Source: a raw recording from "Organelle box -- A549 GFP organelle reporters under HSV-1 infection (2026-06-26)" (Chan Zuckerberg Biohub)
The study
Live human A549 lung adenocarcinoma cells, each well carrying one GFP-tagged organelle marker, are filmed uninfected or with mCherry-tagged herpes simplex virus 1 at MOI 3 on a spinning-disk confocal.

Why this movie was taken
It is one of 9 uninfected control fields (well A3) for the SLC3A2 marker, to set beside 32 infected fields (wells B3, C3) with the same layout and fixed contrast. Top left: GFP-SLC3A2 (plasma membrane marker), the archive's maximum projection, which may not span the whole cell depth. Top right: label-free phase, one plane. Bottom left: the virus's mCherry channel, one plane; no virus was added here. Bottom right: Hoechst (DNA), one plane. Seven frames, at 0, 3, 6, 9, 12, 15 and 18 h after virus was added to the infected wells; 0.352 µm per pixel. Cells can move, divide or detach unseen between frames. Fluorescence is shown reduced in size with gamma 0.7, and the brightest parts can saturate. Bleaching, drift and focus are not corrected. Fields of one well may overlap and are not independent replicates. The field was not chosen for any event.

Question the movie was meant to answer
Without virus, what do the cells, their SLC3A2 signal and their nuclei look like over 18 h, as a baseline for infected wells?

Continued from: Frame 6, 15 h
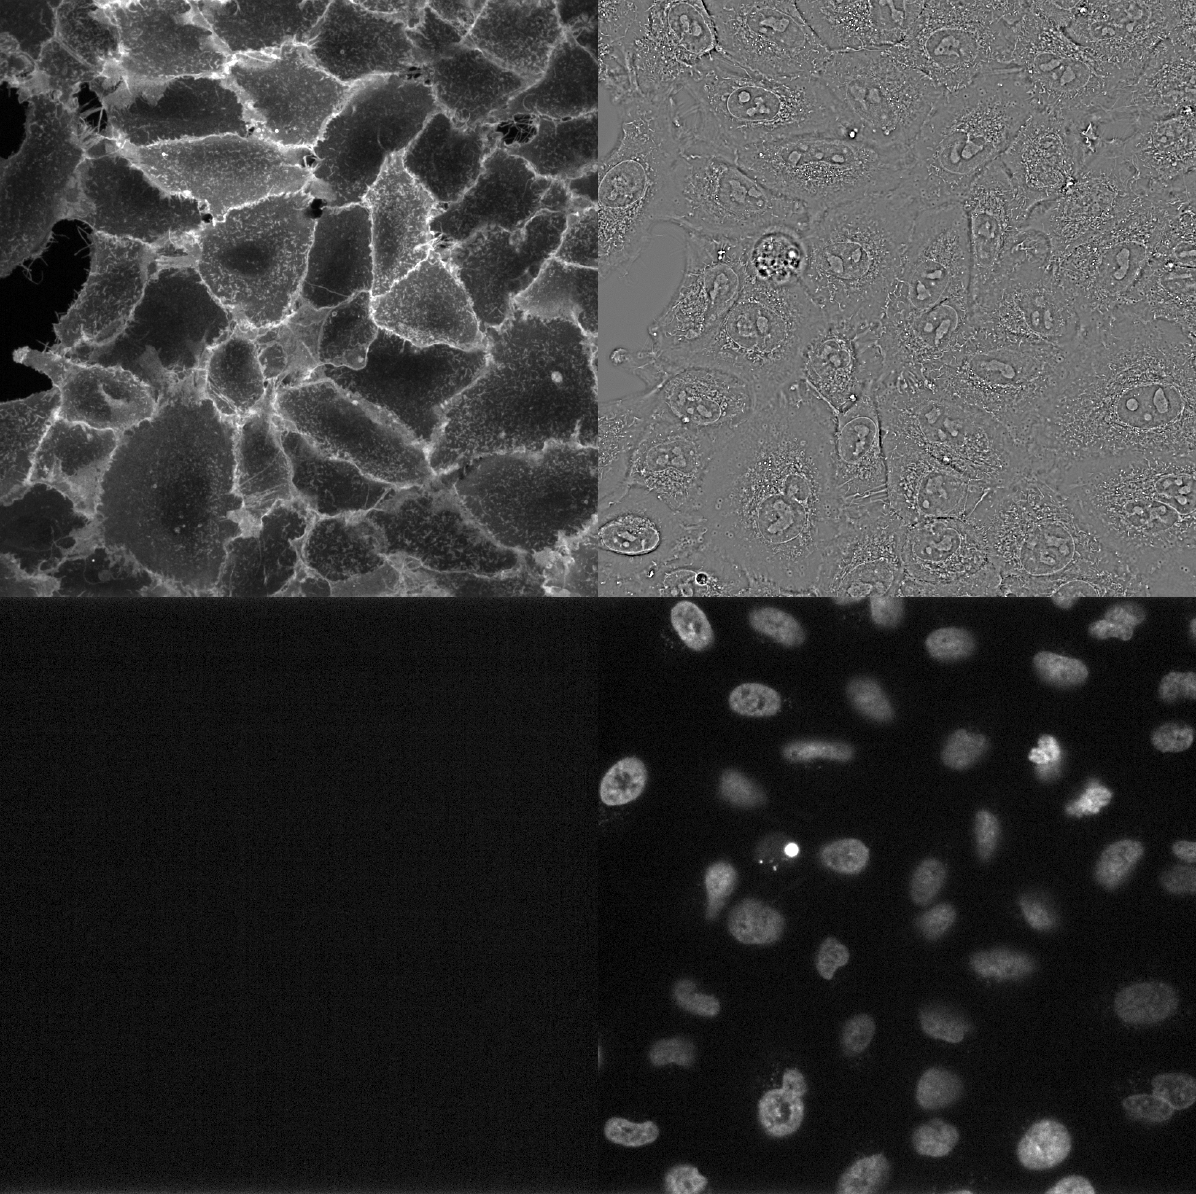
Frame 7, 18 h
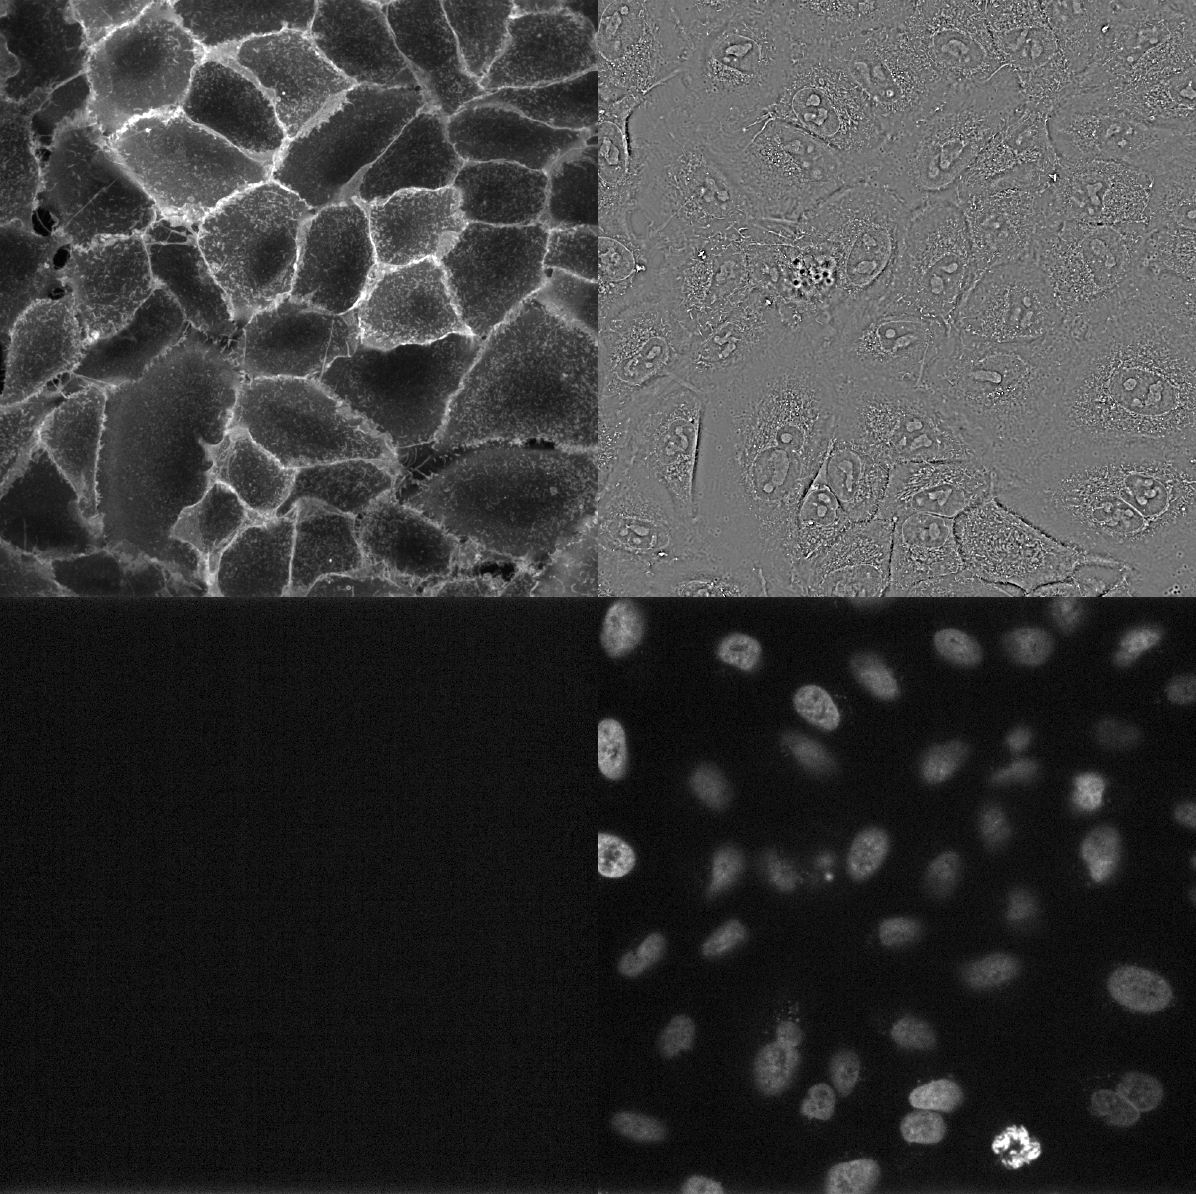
The A549 sheet has nearly closed: cells beside the open edge have moved into it, leaving small holes crossed by SLC3A2-positive strands. Cell-free area, about a third of the field at 0 h, is now well under 1%. Many ruffled, overlapping borders have become straighter, thinner seams, probably as contacts mature under crowding. The SLC3A2-bright daughter pair stays bright and rich in short projections while flattening into polygons.

Division continues in the crowded sheet. Near the lower edge, a cell has reached prometaphase with a ring of condensed chromosomes; the large, bright nucleus there earlier suggests it was in G2. Of the two lumpy upper-right nuclei, one probably remains compact while the other has dimmed.

The apoptotic body has flattened into a granule cluster, its intense DNA mass reduced to faint dots at the border between the projection-rich neighbour and the next cell. Airway epithelial cells can engulf apoptotic cells (PMC7448217), so uptake and digestion are possible, though breakup or focus could give the same picture. A large right-hand cell holds two nuclei pressed together within one SLC3A2 outline, so it is probably binucleate, and the lobed nucleus persists. Both occur without virus; mCherry stays empty.

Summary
A549 cells crawl, adhere and divide, turning loose islands into an almost closed sheet; cell-free area falls from about a third of the field to well under 1%. SLC3A2, the heavy chain of an amino acid transporter complex, marks their membranes throughout. At 0 h it labels short projections and a few seams between spread interphase cells. From 3 to 6 h the cells exchange neighbours, narrow the gaps and build long, straight SLC3A2-rich borders, leaving tethers that are probably retraction fibres. A probable late-division pair appears at 9 h. At 12 h prophase, prometaphase and telophase figures coexist, and mitotic cells retract and look SLC3A2-bright, probably because their membrane is folded. By 15 h the likely daughters of all three are respreading, other pairs mark unseen divisions, and nuclei are much more numerous, at least 44 against roughly 20 at 0 h, though cells also move in. At 18 h another cell is in prometaphase, most borders are thinner and the open edge is nearly filled. Few cells die: one early apoptotic body fragments, and the body seen from 9 h, possibly a different one, has broken up by 18 h.

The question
Partly answered. Without virus, the cells stay spread, motile and proliferative. SLC3A2 remains at the surface and shifts from projections on separate cells (0 h) to a near-continuous network of borders (15 and 18 h). Its mean signal over cell-covered area rises about 1.4-fold here, but changes little or falls in two other uninfected fields of the well, so a rise is not a general baseline; gap closure is shared by all three. Most nuclei stay oval with nucleoli; the exceptions are mitotic or newly divided (9 to 18 h), lobed (3 to 18 h), paired in one cell (12 to 18 h) and apoptotic (0 to 18 h). mCherry stays essentially empty, apart from one faint spot at 6 h on a phase-bright, Hoechst-positive particle. In one infected field checked for contrast, gaps reopen, SLC3A2 signal over covered area halves and Hoechst gathers at nuclear rims, none of which occurs as a trend here. Because density itself changes SLC3A2 pattern and cell shape, infected wells need time- and density-matched comparison. Few fields, 3 h gaps and possible focus drift leave division rate, death rate and true SLC3A2 levels unsettled.

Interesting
1. A large, flat cell near the lower edge keeps a nucleus with a side lobe from 3 to 18 h, and a right-hand cell holds two nuclei pressed together from 12 h. Both have faint Hoechst specks nearby at 15 and 18 h, but similar specks lie beside some ordinary nuclei from 0 h, so they do not mark the abnormal ones. Other uninfected fields also contain binucleate or multilobed nuclei. Missegregation, failed cytokinesis or fusion could explain them. Persistence is clear; cause is a guess. Lamin and cGAS staining, DNA-content measurement and faster lineage imaging would test this; a mycoplasma assay would check one source of specks.

2. The telophase cells at 12 h probably become the pair that remains SLC3A2-bright and projection-rich through 18 h. Their probable parent was already brighter than the field median at 6 and 9 h, which favours inherited high expression over retained post-mitotic folds alone. I am moderately sure of the lineage, less of the cause. Tracking parents and daughters with surface CD98 staining and a second membrane dye would separate these.

3. From 6 h an apoptotic body stays within about 20 µm of the nucleus of what is probably one projection-rich neighbour, then becomes a granule cluster with faint DNA by 18 h. Airway epithelial cells can engulf apoptotic cells (PMC7448217), so the neighbour might hold and digest it. Confidence is low, since the body at 9 h may be a different one; z-stacks with a pH-sensitive corpse label and blocked phagocytosis would tell uptake from breakup.

